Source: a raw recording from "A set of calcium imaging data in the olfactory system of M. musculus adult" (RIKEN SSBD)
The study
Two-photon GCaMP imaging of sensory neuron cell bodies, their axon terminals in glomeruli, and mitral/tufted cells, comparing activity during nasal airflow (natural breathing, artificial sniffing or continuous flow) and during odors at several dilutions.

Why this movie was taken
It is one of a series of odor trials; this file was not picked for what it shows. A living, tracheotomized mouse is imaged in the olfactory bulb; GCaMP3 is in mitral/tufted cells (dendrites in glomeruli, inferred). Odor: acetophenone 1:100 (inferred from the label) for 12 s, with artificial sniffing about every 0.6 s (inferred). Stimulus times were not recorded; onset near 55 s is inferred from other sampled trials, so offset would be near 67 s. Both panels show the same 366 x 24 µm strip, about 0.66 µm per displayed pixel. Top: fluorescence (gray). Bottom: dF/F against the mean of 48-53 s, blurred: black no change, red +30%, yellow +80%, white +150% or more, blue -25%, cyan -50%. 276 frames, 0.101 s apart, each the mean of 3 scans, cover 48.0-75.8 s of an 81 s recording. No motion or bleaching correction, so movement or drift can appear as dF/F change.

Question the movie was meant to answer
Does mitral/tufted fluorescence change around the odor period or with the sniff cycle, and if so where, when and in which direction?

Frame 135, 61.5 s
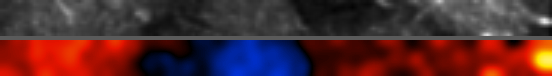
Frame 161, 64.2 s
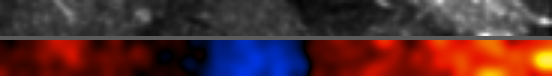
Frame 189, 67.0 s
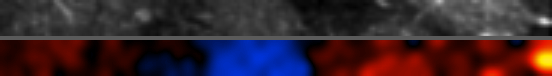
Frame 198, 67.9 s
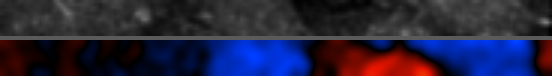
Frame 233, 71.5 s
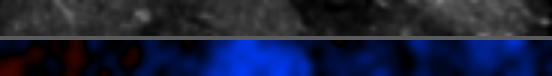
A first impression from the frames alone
Off-type volleys beside a glomerulus that has just gone silent. Seen: at 67.1 and 67.7 s these processes give their largest volleys since about 57.5 s, over 40% at the core, while the right tuft falls below baseline. The two opposite signals meet at a sharp oblique border that follows the tuft edge. A small crest follows at 68.8 s and then they are quiet. Inferred: these processes probably belong to another glomerulus or to juxtaglomerular cells, released from lateral inhibition or tuned to falling odor. The release would have to be brief, because the right tuft stays low afterwards. Notes say three other trials show smaller versions.

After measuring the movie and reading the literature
A glomerulus border briefly brightens when odor stops
When the odor ends, a small patch of nerve-cell branches beside a large odor-driven cluster brightens for about a second, in step with the sniffs, while the cluster falls below its resting level; this happened in all four trials of one field in one mouse.

The cause is untested: there is no odor trace, sensory-axon recording or inhibition block. The event itself is real in 4 of 4 trials of one field, one mouse, one odor and one dilution.

At odor end a dim patch between the dark gap and the right tuft brightens while the tuft shuts off. In the main movie it averages +41% late in the odor, then reaches +56% at 67.1-67.2 s and +82% at 67.7 s, with a crest of +32% at 68.8 s. The cycle from 67.3 s is 10.6 SD above late-odor cycles; in the other trials it is 5.7, 4.0 and 3.8 SD. Of 138 tiles, 9 rise in all four trials and 3 in three, all in this patch; 124 rise in none. Frame averaging and the excerpt could not create so local a rise. Blurring smooths the colour border, but the patch is present in the gray panel. Uncorrected detector offset alters the percentages, not the direction, and a one-pixel shift changes the patch by only about 4%. An axial shift is unlikely but not excluded.

"Off-type" needs correcting. The patch responds from odor onset (+82-88%), about 0.5 s later than the tuft, and pulses with every sniff, peaking about 0.4 s after the tuft in a 0.6 s cycle. The offset crests keep that phase. After correction for indicator decay, the first volley exceeds the late-odor mean in 4/4 trials, but the second does so in only 2/4 across the whole zone, though 4/4 in its core. Some of the crest is thus summation of pulses.

The excess starts 0-0.3 s after the tuft falls and ends within about 1.5 s although the tuft stays low. Lost inhibition alone is therefore not enough. I favour residual odor acting on a separate population, probably another glomerulus's edge, whose suppression fades before its excitation (45%). A close rival is receptor input that responds best at intermediate concentration as odor clears (35%). Inhibition by the tuft is not shown, and when the middle glomerulus collapses at 57-60 s the patch falls too in 4/4 trials.

No source paper was found. The nearest paper opened, PMC13066794, already reports opposite ON and OFF behaviour in mouse mitral/tufted glomeruli and proposes release of inhibition. OFF juxtaglomerular cells (PMC3578271) and non-monotonic glomeruli (PMC11908152) are also known. What is left is a sniff-resolved example at a sharp border: a new case of a known kind. Decisive tests are lower dilutions in this field, a recorded odor trace and sensory-axon imaging.

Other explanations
1) Sensory-side: the zone's receptor input is saturated, adapted or partly blocked at 1:100 and peaks at an intermediate concentration as odor clears. About 35%. For: non-monotonic M/T glomeruli are common (PMC11908152); brief, sniff-locked, self-ending. Against: no separate early burst at onset in 4/4 (the zone climbs over 2-3 cycles), although concentration may rise too fast to resolve. Not separable from the lead here.
2) Intrinsic rebound or juxtaglomerular OFF cells. About 12%. Against: the zone is excited, not suppressed, during odor and follows the sniffs.
3) Focus shift, motion, haemodynamics or display scaling. About 5%. Against: tiny in-plane shift, neighbours not rising, trial maps correlate 0.95-0.97. No z-stack or structural channel, so an axial shift is not fully excluded.
4) Optical mixing or slow indicator decay from neighbours. Under 3%: no tile outside the patch rises repeatedly and decay constants of 0.54-0.66 s cannot make a rise.

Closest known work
Nearest: PMC13066794 (opened, passages only): two-photon imaging of M/T glomerular dendrites in awake Thy1-GCaMP6f mice; distinct, anticorrelated ON and OFF ensembles, suppression of glomeruli after offset, rebound excitation, and release of inhibition proposed. Same: opposite offset signals in M/T glomerular dendrites. Left as new here: sniff-by-sniff timing of a brief offset increase in an odor-excited zone at a sharp border with a silenced tuft.
PMC3578271 (opened, passages): juxtaglomerular OFF neurons, shown by varying stimulus length. Differs: dye-loaded cell bodies, OFF cells rather than odor-excited processes.
PMC11908152 (opened, passages): nearly half of M/T glomeruli are non-monotonic in concentration, with interglomerular inhibition in the model. Compatible with both leading readings; the searched passages showed no odor-offset result.
PMC6367436 (abstract opening only): strong lateral inhibition scarce, a caution against assuming it comes from the nearest glomerulus.
PMC4801895 (opened by word search, no match).

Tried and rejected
Motion: registration in two sub-regions and forced +/-1 px shifts; too small. Baseline scaling: unscaled linear fluorescence also rises from late odor to offset (31.7 to 36.9, 31.6 to 35.2, 30.0 to 32.6, 28.9 to 33.3). Detector offset of 5-15 units: direction unchanged in 4/4. Slow decay: cannot make a rise. Continuation of the late-odor rhythm: rejected by cycle means and templates. Pure OFF response: rejected, onset response +82-88%.
Against my own first account: uniformly enlarged volleys are not supported across the whole zone (second volley 2/4 trials above the late mean), and the part nearer the tuft (x 385-425) has weaker decay-corrected peaks than late odor in FOV1_10 and FOV1_7 and about equal in FOV1_6. A filled trough as a mark of tuft-timed inhibition: clear in the core in 3/4 trials, absent in FOV1_6, and inconsistent in the whole zone; not relied on. Release by the middle glomerulus: 0/4 trials.

